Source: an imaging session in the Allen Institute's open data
# Motor cortex cells that switch on after the last lick forecast the next burst of a conditioned neuron

A mouse earned water by activating one neuron in its motor cortex. Sometimes that neuron burst within a second of the starting tone. Sometimes it stayed quiet for ten seconds and the trial was lost. Part of the difference was visible beforehand in other cells. When they were in a favourable state before the tone, 27 of 28 trials earned water and 16 took less than two seconds. In the least favourable state, 16 of 27 earned water and only one was that quick.

The cells that heralded success were largely those that switched on when the mouse finished its previous drink. In this patch of cortex, preparation for a trial may begin at the last lick of the trial before and build during the wait. A second group of cells looked like the conditioned neuron's targets, because they fired just after it. They barely responded, however, when it burst between trials, and they fired at the spout's arrival even when it had not burst.

## The circuit and the task

The upper layers of motor cortex, layers 2 and 3, combine input from sensory cortex, frontal cortex and thalamus. Their excitatory cells connect to one another and to the deeper cells that send commands out of the cortex. A brain-computer interface gives one such cell a known job, so the surrounding activity can be read against a known output.

This recording followed 23 hand-picked excitatory cells, 125 micrometres deep in the primary motor cortex of a seven-month-old female mouse. They expressed the calcium indicator GCaMP6s and were imaged about 19 times a second, for 3.6 minutes at rest and then for 16 minutes of the task. Activity is given as percent brightness above each cell's baseline, and changes as percentage points. “Neighbours” means the other 22 cells in a field about 0.8 mm wide. Their distances from the conditioned neuron are unknown.

Each trial began with a tone, with a water spout out of reach. Whenever the conditioned neuron was brighter than a fixed threshold, the spout stepped toward the mouth. If it covered 6 mm within ten seconds, a lick released water, and the spout stayed at the mouth until 0.2 s before the next tone. The next trial began after a pause, once the neuron had been quiet for half a second. The mouse earned water on 62 of 83 trials. Below, a “fast” trial is one in which the spout arrived within two seconds.

Mice in this task are known to raise the conditioned neuron's activity within tens of trials (Daie and colleagues, 2026, bioRxiv preprint, PMC12991118). That study also found that activity between trials is modulated when drinking ends, and that it predicts shorter trials. This session, from the same laboratory, agrees, and shows how the effect is divided among individual cells. All measurements below come from this one session.

## 1. The conditioned neuron began to burst early, and then improved no further

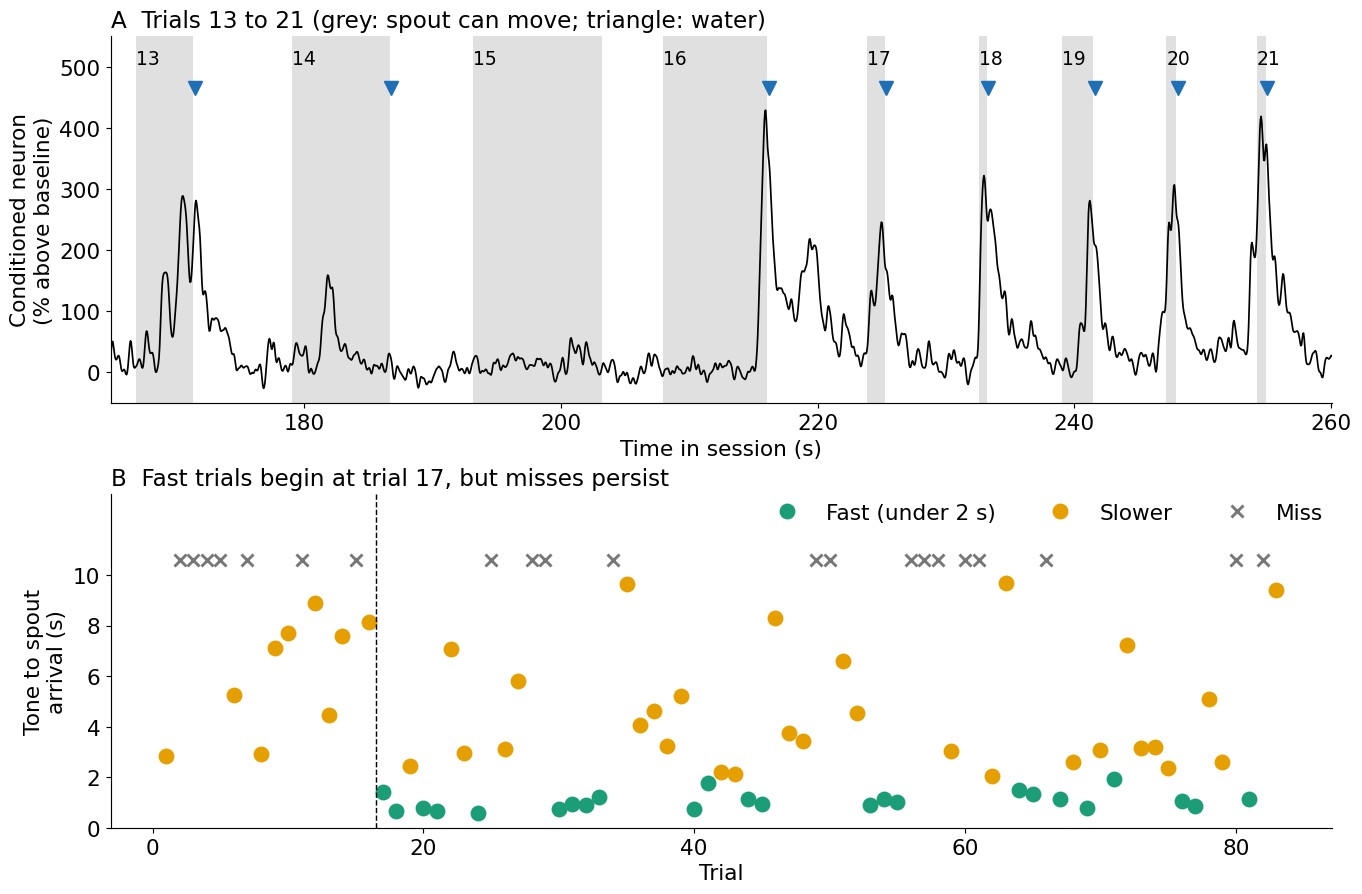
In the first 16 trials the mouse succeeded nine times, with a median wait of 7.1 s and no fast trials. Trial 16 ended with a burst of about 400%, well above the neuron's previous best in the task of about 290%. Four of the next five trials were fast. From trial 17 onward, 53 of 67 trials succeeded, with a median wait of 2.2 s, and 24 were fast. A step this large at any point in the session arose in fewer than 2% of shuffled trial orders, but in 6 to 12% when good and bad trials were allowed to come in runs. A true switch is therefore likely but not certain.

The clearest change was in timing. The neuron's mean activity in the two seconds after the tone tripled, from 29% to 88%. Its baseline also brightened by about 12%, toward the fixed threshold, but at least 21 of the 24 fast trials would have been fast without that help. Its rewarded bursts did not grow reliably (median peaks of 194% and 252%, p = 0.32), and the rise in success rate was itself uncertain (p = 0.11). After the switch there was no further gain in speed. Fast trials alternated with misses to the end.

The change was shared. One neighbour, here called the partner, gained 81 points over the same two seconds, against 59 for the conditioned neuron. A plausible reading is that the mouse found a state or an action that engages a group of cells, and afterwards entered it only some of the time. The large rewarded burst on trial 16 may have been the teaching event, but one coincidence cannot establish that.

## 2. Neighbours forecast the trial before it began

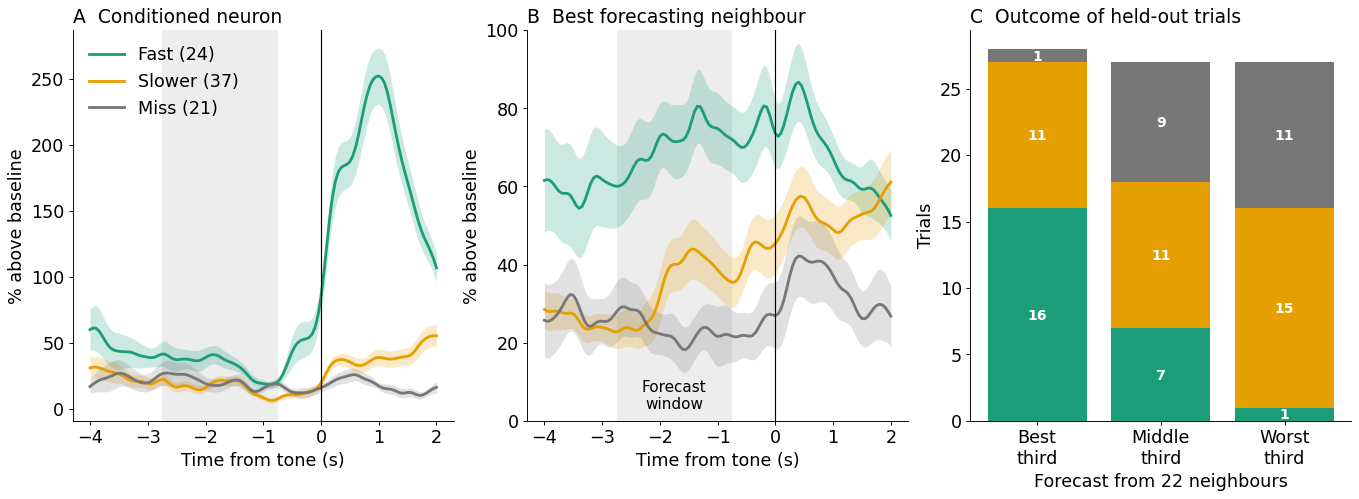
Between 2.75 and 0.75 s before the tone, the conditioned neuron was near baseline, as the task required at the end of that window. Its rank correlation with speed, counting misses as slowest, was 0.26, and reached 0.41 only in the last half second before the tone. One neighbour gave earlier notice. In the same window it stood at 71% before fast trials and 24% before misses, a correlation of 0.47. In the figure, bands show standard errors.

Eight neighbours individually carried a reliable signal. Six were more active before quick trials, including the partner, and two were more active before slow trials. The favourable state was therefore a pattern, with some cells up and others down. The background glow shared by all cells did not predict speed.

Together the 22 neighbours forecast speed with a correlation of 0.51, on blocks of trials that had not been used to build the forecast. None of 75 time-shifted controls did as well. The best third of forecasts led to a median wait of 1.6 s and the worst third to 8.9 s, with misses counted as ten seconds.

The forecast did not simply separate the early session from the late, because it was still 0.51 after the switch. It was also 0.51 without the best cell. It remained 0.40 after allowing for the previous trial, the stage of the session, brain movement, background glow, time since licking and the conditioned neuron's own level. On five fast trials the conditioned neuron was already rising before the tone. Leaving those out gave 0.46.

The forecast worked after rewarded trials (0.58, 61 trials) but was not detectable after misses (0.18, 21 trials, p = 0.44). Too few trials followed misses to show that the two cases really differ.

The probable mechanism is that ongoing activity sets the starting point from which the circuit responds to the tone. Using targeted stimulation, Daie and colleagues found that cells active before a trial give net excitation to the local network. Such drive could hold the conditioned neuron just below firing. A ready posture, reported to the cortex by the body, would fit these data equally well.

## 3. Drinking quieted half the cells, and the last lick switched the forecasters on

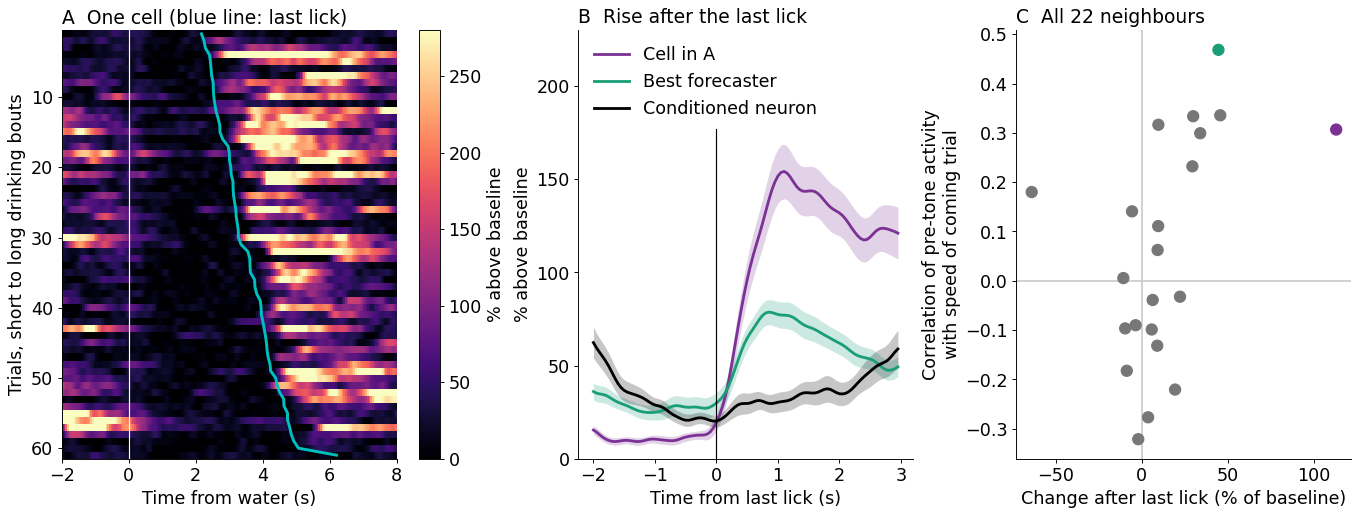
Water did not excite this population as a whole. Between 1.2 and 2.2 s after delivery, while the mouse licked about seven times a second, 12 of the 23 cells were below their session average (nine once the shared background was removed) and five were above it. When licking stopped, 11 cells rose, and nine still did so without the background. Five clear examples reached half their rise 0.3 to 0.6 s after the last lick. The conditioned neuron did not join them.

The strongest, the last-lick cell, climbed by 114 points on average and rose after 85% of drinking bouts. Bouts lasted from 2.2 to 6.2 s, which separates the end of licking from any fixed delay after water. In this cell and in the best forecaster, onset tracked the length of the bout (correlations of 0.60 and 0.71). It did not track the time of the next tone (−0.05 and −0.13). The last-lick cell then stayed active through the wait, at 111% before tones that followed a reward and 25% before tones that followed a miss.

Across the 22 neighbours, the more a cell rose after the last lick, the better its activity before the tone heralded a quick trial (correlation 0.59). The rise itself was a weaker guide to any one trial. Its size predicted the next trial's speed in the best forecaster (0.32) but not in the last-lick cell (0.07). In the five cells that rose most, activity about a second after the last lick correlated 0.36 with speed, against 0.58 before the tone. Part of the favourable state therefore seems to take shape during the wait.

The two leading cells had different histories. The last-lick cell responded from the start, with 97 points over the first nine rewards and 115 afterwards. The best forecaster rose by only 9 points over those first rewards and by 50 afterwards. That comparison is tentative (p = 0.016, one of five cells examined). It would fit the published proposal that learning recruits extra cells into an existing preparatory group.

One likely mechanism is release from inhibition that accompanies licking. Release alone seems insufficient for the last-lick cell, which was far more active after drinking than after a miss, when there had been no drinking to suppress it. It may also receive an excitatory signal that the bout is over, or sense the spout, which waited at the mouth only after rewards. Cerebellar Purkinje cells are known to change their firing ahead of the end of a lick bout (Gaffield, Sauerbrei and Christie, 2022, eLife, PMC9075950). A route from there through the thalamus is a guess.

## 4. Each reward sat within an ordered sequence lasting about six seconds

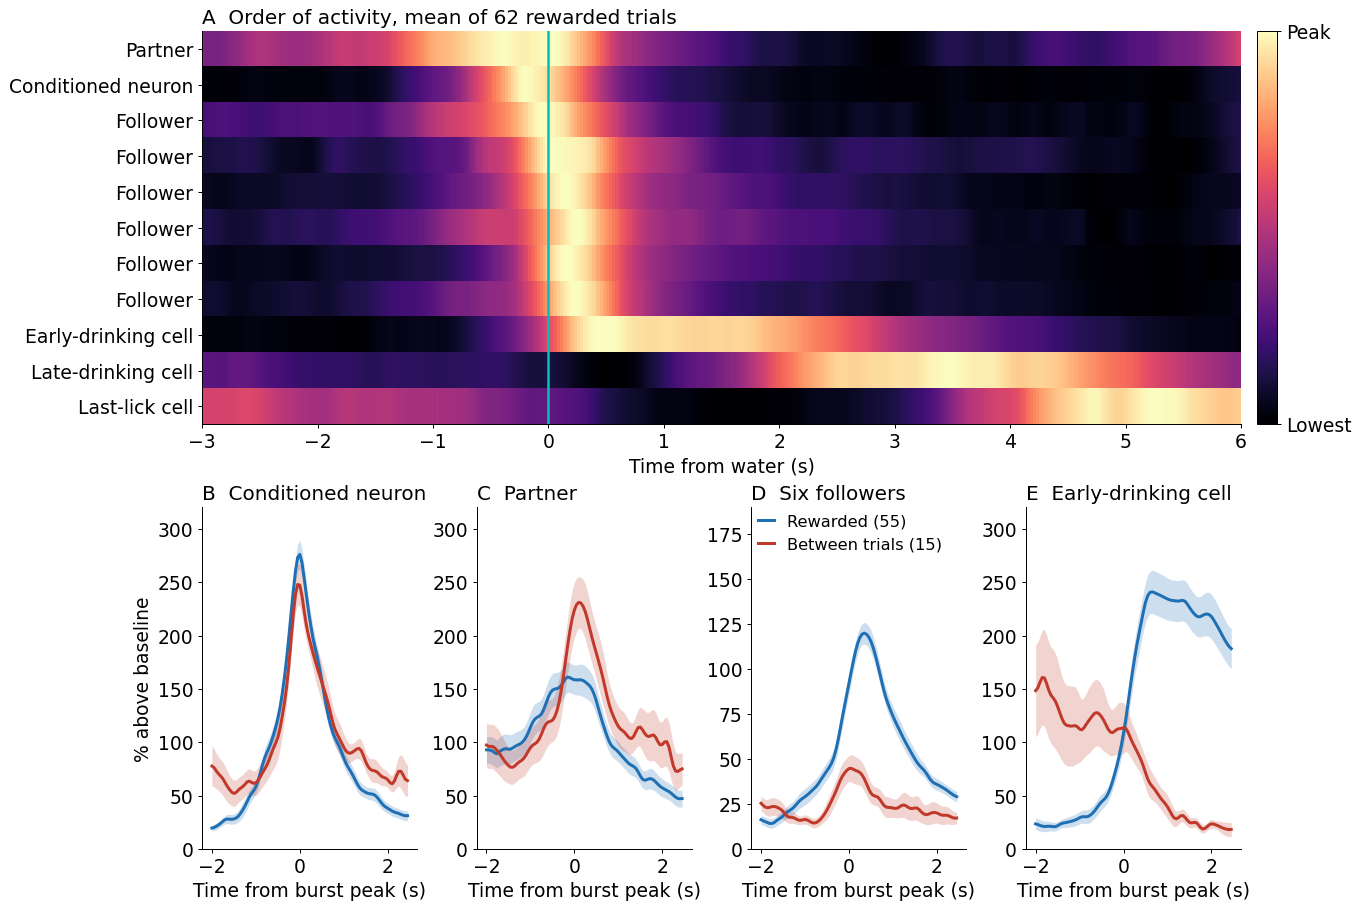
Around the spout's arrival, 19 of the 23 cells brightened. Much of that was a shared glow, probably from surrounding axons and dendrites, and 11 cells remained once it was removed.

The strongly responding cells came in a consistent order (panel A). The partner reached half its rise about 1.2 s before water, and the conditioned neuron 0.7 s before. Six followers did so between 0.65 and 0.23 s before water, and peaked 0.15 to 0.4 s after the conditioned neuron. An early-drinking cell rose just as the water came and held its level for about two seconds. A late-drinking cell, which had been suppressed during the approach, reached half its rise at 1.9 s and peaked near 3.5 s. The order of these ten cells repeated between odd and even trials (correlation 0.95), although closely spaced followers cannot be ranked with confidence. The last-lick cell closed the cycle.

The start of the trial by itself did little. On slower and missed trials only two cells rose by more than 25 points after the tone. No cell was indifferent to every event, but four changed by only about ten points, which is within reach of background contamination.

The gaps in the sequence are far longer than synaptic delays. It probably reflects successive inputs as the mouse acts, senses the spout, licks and stops. The conditioned neuron's place just ahead of water is guaranteed by the task. The partner's lead is not, but it vanished in bursts between trials, when the two rose together. The partner is therefore more likely to share the drive behind the burst than to supply it.

## 5. The followers tracked the arriving spout and the start of licking more than the burst

The conditioned neuron also burst 15 times between trials, in ten separate intervals, when it could not move the spout. These bursts were nearly as large as the 55 clear bursts that earned water, with median peaks of 209% and 245% (p = 0.34). They provide a natural test of what the burst itself brings with it (panels B to E).

The partner still took part, rising by 112 points against 47 during rewarded bursts. The six followers mostly did not. They rose by 91 points after rewarded bursts and by 16 after bursts between trials (p < 0.001, counting each interval once), whether the preceding trial had been won or lost. The early-drinking cell fell on average, because ten of these bursts came while it was still fading from a drink. In the five that followed a miss it rose by 58 points, against 172 after rewarded bursts.

Nor did the followers need a burst. On seven successes the spout crept over its last stretch while the conditioned neuron was only weakly active. The followers still stood at 133% around the water, against 117% on the other 55, in some cases having risen earlier in the approach. Across all rewards their activity was unrelated to the size of the burst (correlation −0.06).

Five further bursts came during trials and moved the spout without delivering it. These recruited the followers by 87 points on average, so water does not seem to be required. The three largest responses came when the tongue reached the spout within a second and a half, and the other two were about 50 points. By contrast, 58 isolated spout advances of one or two steps, mostly far from the mouth, evoked no reliable response in any cell.

The followers are therefore unlikely to be driven simply by the conditioned neuron. They probably signal the spout coming within reach or the start of licking. The two cannot be separated here, because licks that missed the spout went unrecorded.

## 6. One cell responded far more strongly to quickly earned water

The water valve opened for the same time on every success, yet the early-drinking cell distinguished sharply among rewards. It averaged 284% after the 24 fast trials and 113% after the 20 successes that took more than four seconds. Its correlation with waiting time was −0.60.

Longer drinking does not explain this, because bout length was unrelated to waiting time. Fast trials did have larger bursts in the conditioned neuron, but the correlation stayed at −0.54 after allowing for burst size, bout length and trial number. No other cell, examined in the same way, showed a reliable dependence.

Because this cell began to rise before the water came, taste cannot be what starts it. It might signal the value of a reward obtained with little delay. A simpler guess is that the ready state persists into drinking and amplifies this cell's input. Either way, the circuit still held a record of how the trial had gone two seconds after it was won.

## 7. The task changed which cells were active, and which were active together

Sixteen cells were more active in every stretch of the task than in the equally long rest period, or 15 after allowing for the brighter baseline during the task. The share of time spent clearly above baseline rose from 5% to 17% in the conditioned neuron, from 5% to 36% in the partner, and from 1% to 25% in the last-lick cell. Two cells did the opposite. They were active for 24% and 22% of the rest period but only 4% and 3% of the task. The best forecaster was active 23% of the time in both, so its value lay in when it fired.

At rest, the conditioned neuron and its partner were unrelated, with a correlation of 0.04. Their correlation was already 0.64 in the first 16 trials, before any fast trial, and was 0.43 afterwards. This argues against the idea that the day's learning built their partnership. More probably, engaging in the task turns on an input that both receive. The rest period was short and the partner seldom fired in it, so a weak coupling at rest could have been missed.

## What remains open

The simplest account is a cycle. Drinking quiets much of the circuit. The end of drinking switches on a set of cells, whose activity through the wait varies from trial to trial. When that set is strongly active, the next tone is soon followed by a burst in the conditioned neuron. The followers fire as the spout comes within reach, and drinking begins again. Every link in this account is a correlation, and no synaptic change was measured.

The main rival is body movement, because no record of limbs, face or pupil was available. The mouse may have driven the neuron with a movement, and the favourable state may be the posture that precedes it. Movement of the brain itself seems a smaller concern, although it was tracked only about once a second. It was about 2 micrometres around reward and accounted for a median 5 to 7% of each cell's variance. Allowing for it reduced the last-lick cell's response by 20 to 30% and the best forecaster's by about 10%.

The pause after each trial also contained a period of about two seconds logged as blue-light stimulation, within which two thirds of the last licks fell. Whether light reached the brain is unknown, as is the identity of a virus injected four months earlier. The traces dimmed abruptly by about 5% during that period, apparently an instrument effect, which was allowed for. No cell responded to the period after misses, and the last-lick responses did not follow its end.

Finally, the cells were picked by hand from one field in one mouse whose earlier training is not documented here. Their proportions are not a census of motor cortex.

